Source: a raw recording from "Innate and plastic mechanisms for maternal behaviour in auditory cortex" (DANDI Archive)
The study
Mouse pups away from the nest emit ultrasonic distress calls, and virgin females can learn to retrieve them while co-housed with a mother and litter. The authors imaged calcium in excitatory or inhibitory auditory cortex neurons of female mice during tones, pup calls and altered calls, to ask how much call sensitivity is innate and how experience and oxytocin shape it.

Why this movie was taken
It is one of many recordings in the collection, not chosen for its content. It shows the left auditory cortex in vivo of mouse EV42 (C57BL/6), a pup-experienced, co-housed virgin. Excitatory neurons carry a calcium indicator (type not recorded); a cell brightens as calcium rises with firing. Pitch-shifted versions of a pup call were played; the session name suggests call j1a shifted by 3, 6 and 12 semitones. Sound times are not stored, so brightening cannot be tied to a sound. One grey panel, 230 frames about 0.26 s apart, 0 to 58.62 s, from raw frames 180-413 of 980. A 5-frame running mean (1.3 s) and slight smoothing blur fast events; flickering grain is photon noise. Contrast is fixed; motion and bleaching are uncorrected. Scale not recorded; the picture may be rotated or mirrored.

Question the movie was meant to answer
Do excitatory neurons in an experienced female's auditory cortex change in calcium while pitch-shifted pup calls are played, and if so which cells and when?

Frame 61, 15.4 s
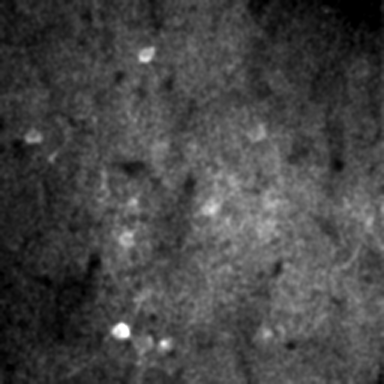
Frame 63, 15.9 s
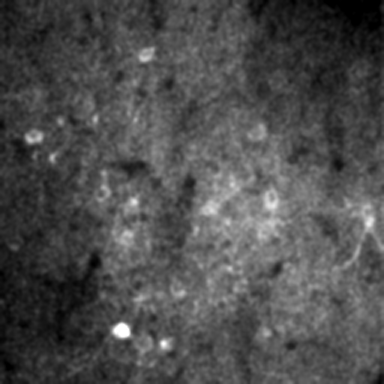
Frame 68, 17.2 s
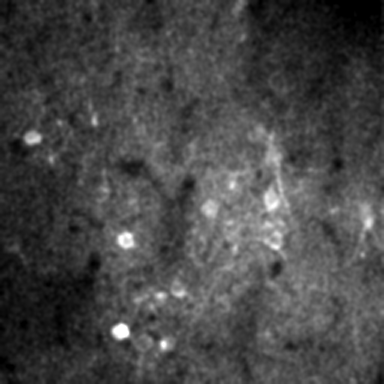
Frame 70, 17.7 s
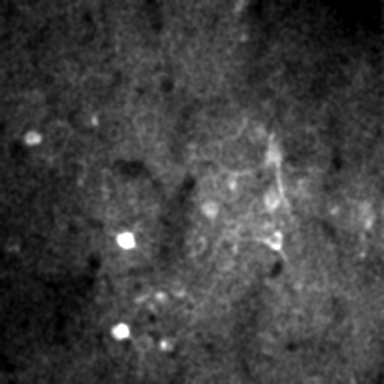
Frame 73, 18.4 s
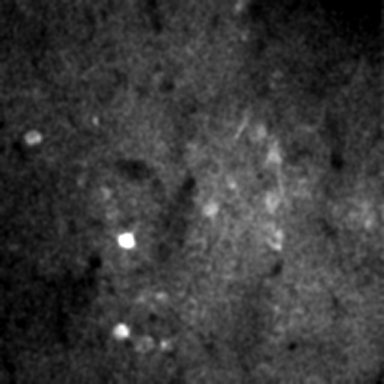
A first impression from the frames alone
Two matching surges recruit different somata while several processes return. Seen: in the surge near 16 s the lower-left cell saturates, the compact spot is bright, and the ring right of the central cell is strong. At the same point 30.7 s later the lower-left cell is barely visible and the spot is absent, the ring right of centre is weak, and the soma right of the lower ring cell is the strongest instead. Yet the right-edge branches, the long strand and triangular soma below the upper-right cell, the short segments above the lower-left cell and a faint process at the top edge appear in both. Established: cortical cells vary from trial to trial. Inference: bulk input may be stable while the firing subset is exchanged, by adaptation, competition through inhibition or a slow state change.

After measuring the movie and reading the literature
Two brain-activity surges share only some cells
Two large waves of activity 31 seconds apart in one mouse's auditory cortex lit up overlapping but unequal sets of cells and fibres, and two cells that seemed to take turns were active together in 3 of 8 events in another recording.

Sound times are not stored and only 230 of 980 frames were supplied, so whether the same input drove both surges, the core of the proposed interpretation, cannot be tested.

Excitatory neurons in this female's auditory cortex joined two large surges, at 16.1 and 46.8 s. The first reader described most contrasts correctly. The lower-left cell saturated in the first surge and barely moved in the second (+1274 versus +66 units), as did the compact spot (+976 versus +13). The soma farther right was stronger in the second (+416 versus +1137) but active in both. Strand, triangular soma and segments returned; the right-edge branch hardly did (+382 versus +66).

The wider count weakens the proposed rule of constant processes and exchanged somata. Of 70 regions, 39 and 29 responded and 21 responded in both; whether 21 exceeds chance depends on threshold (significant at 2 of 4 fixed cuts). Several somata returned at full size and several small structures did not. Processes did lean the reader's way: 8 of 15 kept at least half their size, against 4 of 14 somata. The interval on the difference includes zero, so a moderate effect is not excluded. Over all events, in this movie and in recording 586 of the same field, no criterion made processes significantly more reliable.

Strict exclusion between the two contrasting somata is contradicted: in 586 both were active at 3 of 8 peaks of the lower-left cell. Their overall correlation was not significant in either movie (p = 0.18 and 0.08), so coupling is not shown either.

Processing could have shaped parts of this. The 1.3-s running mean blurs order and merges events, saturation hides amplitude, and the excerpt gives only two big surges. It could not create a saturating response in one surge and none in the other. Drift was at most 0.7 px and the silent cell stayed visible, although its contrast dipped at surge-2 onset and static cells changed contrast between surges. A small axial shift is possible.

The best explanation, inferred, is ordinary variability of sparse recruitment, plus selection of striking examples. Call pitch, arousal and adaptation remain untested causes. I withdraw the claim that partial overlap repeats in all six movies: against a null it was near chance.

The nearest opened paper, PMC12685297, already states that repeats of one sound activate different auditory cortex ensembles. The record does not mention this result and the source paper could not be opened. What remains as new is only a weak lead: similar onset order in the two surges, inconsistent elsewhere.

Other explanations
1. Different pitch-shifted calls drove the two surges, so the subsets reflect tuning. Untestable without sound times; about 35%, compatible with the main explanation.

2. Adaptation, inhibitory competition or slow state change exchanges the firing subset under fixed input. Strict exclusion of the two somata is contradicted: both active in 3 of 8 lower-left-cell peaks in 586. Neither trace correlation survives a circular-shift test (588 rho -0.23, p = 0.18; 586 rho +0.35, p = 0.08), so neither exclusion nor coupling is shown. Strict exclusion about 5%; a partial state or adaptation effect about 25% and untested.

3. The lower-left cell left focus at 46-49 s. Against: drift at most 0.7 px, local texture 0.873 and the soma visible. For: its contrast dipped to 213 from 310 at surge-2 onset, and static-cell contrast shifted between surges (upper-right cell 0.90 and 1.12, upper ring 0.86 and 1.09, lower ring 1.26 and 0.89, against deviations of 0.07-0.09). A small axial shift is possible but would not hide a saturating response; about 5%.

4. Movement or arousal rather than sound. Not testable without behaviour; tissue rose 1.2-1.4 fold in surge 1. About 40%, compatible with the main explanation.

5. Selection of the most contrasting somata and most constant processes. The full region list shows many counterexamples.

Percentages overlap because these causes can coexist.

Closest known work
Nearest, PMC12685297 (opened, passages): different ensembles are activated at each repeat of the same sound in auditory cortex, with high trial-by-trial variability. Same: changing subsets of cells under two-photon imaging. Differs: known tones and many trials. What is left as new here: nothing established; only the onset-order lead.

PMC6737089 (opened, passages): auditory cortex ensembles vary greatly in size, spontaneous and sound-evoked. Differs: tones and avalanche statistics.

PMC4168681 (opened, passages): auditory network events with variable upper-layer involvement. Differs: brain slices, millisecond scale.

PMC6664352 (not opened; abstract opening): review of soma, axon and dendrite calcium signals.

PMC8387235 (opened, passages): same co-housing model; passages concern oxytocin neurons, single units and photometry.

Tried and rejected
Loss of focus or drift as cause of the missing response: judged unlikely, with the contrary contrast shifts listed under rivals.
Process more reliable than soma: not shown between surges or over events in 2 movies. The a check reliability criterion scored the often saturating soma (126,239) as 0 and was replaced in a check.
Mutual exclusion: contradicted by joint activity in 586.
Positive coupling of the two somata, claimed in the first version: withdrawn, shift p = 0.08.
Partial overlap as a repeated finding in 6 of 6 movies: withdrawn; near chance once a null was run.
Surge-to-surge similarity of region amplitudes: rank correlation 0.17, p = 0.15.
Conserved onset order: inconsistent.

